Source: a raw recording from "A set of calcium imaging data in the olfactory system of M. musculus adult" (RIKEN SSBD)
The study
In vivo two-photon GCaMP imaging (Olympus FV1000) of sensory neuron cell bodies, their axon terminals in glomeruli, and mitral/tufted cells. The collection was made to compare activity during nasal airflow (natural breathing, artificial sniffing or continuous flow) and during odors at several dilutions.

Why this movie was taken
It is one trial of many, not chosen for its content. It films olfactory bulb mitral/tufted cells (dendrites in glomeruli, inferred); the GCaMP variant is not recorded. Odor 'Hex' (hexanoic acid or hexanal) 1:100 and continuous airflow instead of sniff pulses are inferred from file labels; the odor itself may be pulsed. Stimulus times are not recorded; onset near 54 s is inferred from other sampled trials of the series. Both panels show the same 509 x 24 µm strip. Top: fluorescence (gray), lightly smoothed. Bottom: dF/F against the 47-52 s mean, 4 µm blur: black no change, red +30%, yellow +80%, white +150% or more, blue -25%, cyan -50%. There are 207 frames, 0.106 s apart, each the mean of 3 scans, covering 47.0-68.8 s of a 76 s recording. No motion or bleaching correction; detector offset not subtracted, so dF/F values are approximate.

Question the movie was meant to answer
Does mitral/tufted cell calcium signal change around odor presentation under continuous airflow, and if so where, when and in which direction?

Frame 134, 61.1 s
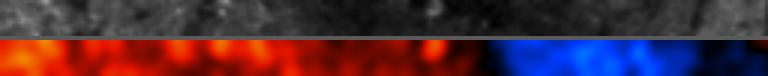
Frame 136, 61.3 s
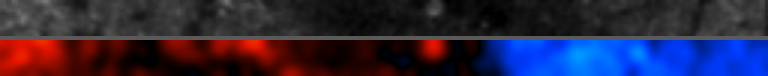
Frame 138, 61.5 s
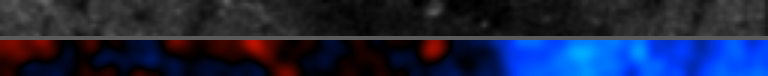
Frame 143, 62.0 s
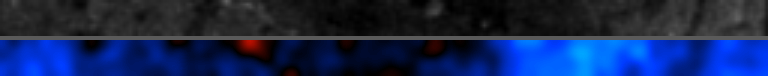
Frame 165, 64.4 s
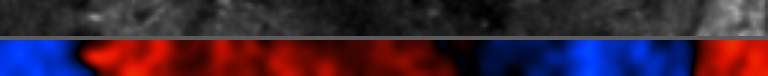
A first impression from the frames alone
Depth of post-odor suppression does not follow strength of preceding excitation. Seen: the far stretch exceeds 150% during the odor yet sinks only 5-10% below baseline, then returns to or above it. The more weakly excited inside of the cleft falls 25-35%, and the extreme far end about 20-25%. The result is alternating suppressed and rhythmic zones with sharp borders. Known: calcium-activated afterhyperpolarisation should, other things equal, grow with the preceding calcium load. Inference: a purely cell-intrinsic after-effect or uniform bleaching fits poorly; glomerulus-specific loss of tonic drive or inhibition from the strongly driven glomerulus fits better. Slow residual calcium could hide an undershoot in the far stretch, but its rhythmic return toward baseline for 7 s makes that weaker late on.

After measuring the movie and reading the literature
After-odor dimming does not follow odor response strength
In one imaged strip of mouse olfactory bulb, the stretch that a smell excited most did not dim most afterwards; some weakly excited patches fell well below their resting level for seconds, and which ones did so differed between two ways of moving air through the nose.

What caused the dips was not tested: neither sensory input nor inhibition was imaged, and all four trials are of one field. What is seen is narrower than the title might suggest. In 4 of 4 trials the stretch most excited by the odor is not the part that sinks deepest afterwards. In the main movie it rises 116-192% and then averages only 1-6% below rest, while the inside of the cleft rises 38-51% and falls 18-30%, and the far end rises 75% and falls 20%. The contrast survives other baselines, time windows and assumed detector offsets, and drift and saturation do not explain it. But the far stretch behaves as about one unit, and among the five weaker regions alone dip and excitation show no consistent relation. The finding is a dissociation, not an inverse law. The far stretch's rise above baseline did not replicate.

Airflow gives the stronger test. From continuous to periodic flow, 5 of 5 weaker regions change against what an excitation-scaled after-effect predicts. The far end is excited half as much but dips deeper (minimum -43/-44% against -24/-25%). The region outside the cleft shows almost no net excitation yet falls 23-25%. In2 is excited more but does not dip. The 4 far-stretch regions go the other way, though lingering odor may be holding them up.

Loss of tonic, partly airflow-driven input fits best, at about 45%. In the same 5 regions the dip deepens where resting brightness is higher, and at the far end sniff-locked modulation falls to 0.14-0.15 of its earlier size. Against it, only the far end reaches the same lowest brightness in all trials, modulation falls only modestly outside the cleft, and it rises inside it. Inhibition directly from the far stretch fits poorly, because the cleft dip outlasts that stretch's activity under continuous flow and is absent while the stretch stays active under periodic flow; inhibition from elsewhere is open. Lingering odor could fill in the cleft's dip under periodic flow, and trial order is unknown.

The nearest paper opened, PMC8059884, already ties mitral/tufted suppression to falling glutamate input, and PMC13116878 describes airflow-dependent basal activity. What remains is the airflow-dependent change of the post-odor map in one field. The likely source, Iwata et al. 2017, could not be read and may plot it. Imaging sensory terminals in both airflow modes, with dilutions and randomised order, would decide: peripheral adaptation predicts matching dips there; bulbar inhibition does not.

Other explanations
1. Cell-intrinsic afterhyperpolarisation scaling with calcium load (about 10%). AGAINST: wrong sign over nine regions in 4 of 4 trials; opposite direction across airflow modes in 5 of 5 weaker regions. FOR / not excluded: 4 of 4 far-stretch regions change in the predicted direction; no relation, rather than an inverse one, among weaker regions; cell types may differ in this current.

2. Inhibition (about 20%). From the far stretch: AGAINST, the continuous-flow dip persists after it is back near baseline (decay 0.2-0.3 s), and under periodic flow it stays raised by tens of percent while the adjacent cleft is not clearly below baseline. FOR: long-active interneurons or glomeruli outside the 24 um strip remain untested.

3. Lingering odor or persistent drive fills in dips (about 15% as whole account, likely a contributor). FOR: under periodic flow A-D stay up with 2.1-2.9 fold sniff modulation, and the cleft has 1.35-1.9 fold, so the cleft's missing dip may be filled in. AGAINST for continuous flow: fast decay to a flat level near zero; it also does not explain the deeper dips at far end and outside under periodic flow.

4. Slow state change, bleaching or trial order (about 5%). Region-specific, odor-locked and replicated within mode, but order is unknown.

5. Imaging or display artefact (about 5%). Drift, repeats and saturation rejected. Raw scans are 3-scan means, the gray panel is lightly smoothed, regions are row averages, and out-of-focus light may mix neighbours; these could blunt a dip or alter percentages but not readily make opposite regional changes. The excerpt ends at 68.8 s, so full recovery is not seen.

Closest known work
NEAREST: PMC8059884 (opened, passages). Glutamate and calcium imaged together in mitral/tufted glomeruli: suppressive calcium responses were sparse and nearly always came with glutamate below baseline, attributed to reduced drive (OSN adaptation, receptor-level inhibition, less external tufted drive), with little evidence for lateral inhibition. Same: suppression as loss of ongoing drive. Differs: measured during odor to 0.5 s after; no continuous/pulsed airflow comparison; post-odor depth against prior excitation not seen in passages read.
PMC13116878 (opened, passages): glomeruli differ stably in basal activity that depends partly on nasal airflow; discussion says this permits graded decreases. Differs: no post-odor dip in passages read.
PMC11908152 (opened, passages): suppression in some glomeruli rises with excitation in others. Differs: during odor, attributed to inhibition.
PMC5719977, PMC8474650 (opened, no hits for my offset/undershoot words), PMC5890244 (opened, one irrelevant hit): no match found.
PMC7335155 (abstract only): OSN antagonism.
LEFT AS NEW: only that, in one field, the post-odor dip map changes with airflow mode and not as prior excitation would predict.

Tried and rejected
Rejected as causes: motion, repeated frames, saturation, assumed offset as cause of the rank order, choice of baseline or post window. Rejected as claims: a general inverse relation of dip to excitation (absent among the five weaker regions); a common brightness floor (1 of 5 weaker regions); F0 change as proof (shared axis, post-hoc exclusion, rho -0.23 over all blocks); far stretch above baseline (not replicated). Uninformative: 3-SD counts under periodic flow, where sniff rhythm inflates the SD; exponential fits for A-D under periodic flow, which hit bounds.

